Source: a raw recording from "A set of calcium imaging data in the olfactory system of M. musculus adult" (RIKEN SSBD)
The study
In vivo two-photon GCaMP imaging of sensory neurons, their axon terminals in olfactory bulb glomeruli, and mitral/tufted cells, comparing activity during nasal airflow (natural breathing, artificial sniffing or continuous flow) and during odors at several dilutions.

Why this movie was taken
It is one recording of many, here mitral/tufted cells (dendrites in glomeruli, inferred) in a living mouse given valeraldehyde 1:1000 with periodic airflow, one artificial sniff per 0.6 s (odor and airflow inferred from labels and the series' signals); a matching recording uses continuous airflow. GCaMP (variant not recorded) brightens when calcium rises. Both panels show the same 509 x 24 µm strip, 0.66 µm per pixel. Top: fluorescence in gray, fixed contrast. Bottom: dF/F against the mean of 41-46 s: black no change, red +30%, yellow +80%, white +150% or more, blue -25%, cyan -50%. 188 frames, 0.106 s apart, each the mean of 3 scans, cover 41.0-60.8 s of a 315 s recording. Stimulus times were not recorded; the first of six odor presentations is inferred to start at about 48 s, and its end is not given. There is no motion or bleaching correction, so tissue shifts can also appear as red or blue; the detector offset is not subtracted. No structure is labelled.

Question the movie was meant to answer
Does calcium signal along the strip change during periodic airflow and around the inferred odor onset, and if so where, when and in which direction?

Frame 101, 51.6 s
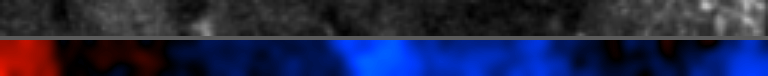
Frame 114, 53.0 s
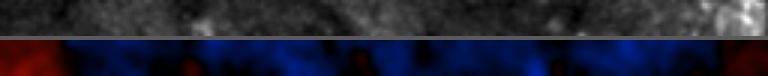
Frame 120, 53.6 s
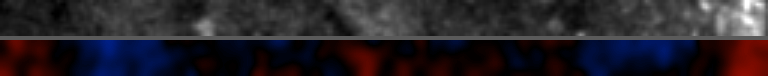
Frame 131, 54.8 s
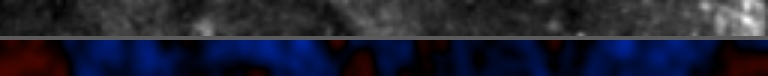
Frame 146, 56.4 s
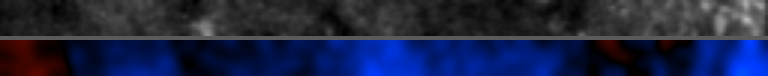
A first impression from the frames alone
After odor excitation the airflow peaks are lost for seconds while troughs hardly deepen. Frames: mid-strip troughs reach about -28 to -30% after odor, close to about -25% before, but sniff peaks drop from 15-19% to at or below the mean and recover over roughly 4 s. At 51.2 s the bright end, normally in step with mid-strip, is raised while mid-strip stays low, so the two early glomeruli uncouple. Loss of peaks with little change in troughs suggests reduced sniff-evoked input rather than simple steady subtraction, though a calcium or fluorescence floor could mimic this. The depression is found only where odor first excited mid-strip and its neighbour; the also-excited late domain is affected more briefly.

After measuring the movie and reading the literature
Airflow pulses shrink briefly after odor excites glomeruli
After one odor exposure in one mouse recording, two neighboring spots in the smell center that the odor had excited answered the next three plain-air puffs about a fifth to a quarter more weakly and stayed dimmer than usual for a few seconds, while another strongly excited spot showed no such change.

The cause of this effect is untested: terminals were not imaged, inhibition was not blocked, and only one of six odor presentations is in the excerpt. What follows is seen in two adjoining domains after one presentation.

Every 0.6 s a puff of air makes most domains of this mitral/tufted strip brighten and fade. Two odor-driven pulses at about 49.3-50.4 s strongly excite mid-strip, its neighbour, a third domain (x 590-700) and the left end, while the bright end and x 215-315 are suppressed.

Afterwards mid-strip peaks fall from +0.165 to -0.045 at 51.3 s, while troughs move only from -0.220 to -0.273; the neighbour behaves similarly. Over the first three post-odor cycles pulse gain is 0.76 and 0.79, outside held-out pre-odor ranges (0.94-1.04 and 0.92-1.06), and it is near normal by 54.2 s. The main asymmetry is therefore real, though peaks shrink rather than vanish and troughs do deepen. It is present in the gray panel and throughout both domains, so blur and colour scaling did not create it.

Of five domains that rose with odor, two are depressed, one shows no depression, and two cannot be judged. The exception, x 590-700, has a noisy baseline that could hide a 20% gain loss, but not a mean drop as large as in the depressed pair unless a decaying odor tail masked it. The claimed uncoupling is a single rising-edge frame; mid-strip stays locked to the puffs, 14-18 ms late.

In the continuous-airflow movie the same two domains dip after odor and x 590-700 does not. That supports a repeatable dip, not repeatable pulse shrinkage, which has no counterpart there. In mid-strip part of that dip never recovers, so slow drift contributes.

Why do peaks suffer more? Fractional loss describes both domains far better than constant subtraction. Against certainty, a subtraction passed through a plausible nonlinear calcium indicator fits mid-strip equally well, and the neighbour nearly as well or slightly better in longer fits. The detector-offset test would not decide it, because an offset scales peak and trough changes equally.

The nearest paper opened reports peripheral habituation of glomerular responses after 30 s of odor; another links suppressed mitral/tufted calcium to reduced glutamate. What is left is the use of plain-air pulses, the seconds time scale and the possible selectivity among excited domains. The source paper was not found, so it may already show this. I regard it as a modest instance of known post-odor adaptation or inhibition.

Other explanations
1. Inhibition of the mitral/tufted tuft or spike after-hyperpolarization, seen through nonlinear GCaMP. For: convex subtraction fits mid-strip as well as gain loss; a dip occurs without sniff pulses. Against: fits the neighbour less well in the shorter windows. About 37%.

2. Linear subtraction. Against: worst of the three models in every window, both domains. About 3%.

3. Hard floor clipping troughs. Against: troughs reach -0.29; hard floors fit worse. A constant detector offset rescales peak and trough changes alike, so it cannot make the asymmetry and subtracting it would not discriminate. About 3%.

4. Leftover odor acting as an antagonist. The left end stays raised for seconds, so lingering odor is possible; no direct test. About 9%.

5. Motion, global brightness, weaker airflow, or slow drift. Against: registration, sharp domain boundaries and unchanged pulses elsewhere. Drift does contribute late: mid-strip -0.023 to -0.033, bright end -0.026 to -0.039 and gain 0.89-0.95. About 3%.

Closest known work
Nearest: PMC4585128 (passages opened): mouse mitral/tufted GCaMP2; a 30 s odor reduces later odor responses for minutes with nerve-evoked responses spared, so adaptation looks peripheral. Same: weaker postsynaptic glomerular signal after odor. Differs: long odor, minutes, odor tests. Left as new: plain-air pulses shrinking for seconds after about one second of odor, in some excited domains only.

PMC8059884 (passages opened): suppressive mitral/tufted calcium responses nearly always come with a fall in glutamate. Same: favours loss of drive. Differs: odor-evoked suppression, not post-odor air pulses.

PMC6397952 (passages opened): mitral/tufted spiking depends on the previous sniff's concentration. Differs: spikes, odor steps.

PMC11908152 (passages opened): stronger excitation goes with stronger suppression in other glomeruli during odor.

PMC3610170, PMC8275716 (passages opened): mitral/tufted odor calcium signals; the passages read do not describe this effect.

PMC7335155 (abstract only): antagonism in sensory neurons, relevant to rival 4.

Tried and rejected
Linear subtraction, hard floor, motion, whole-field change. Blur or bleed from one edge. Uncoupling or a large phase shift. Depression of x 590-700: none detected, weak power for gain. Left end and x 85-170: cannot be judged. Searches for post-odor undershoot, presynaptic inhibition, airflow mechanosensation, receptor mechanosensitivity and peripheral adaptation returned no title or abstract reporting shrunken air pulses in just-excited glomeruli.

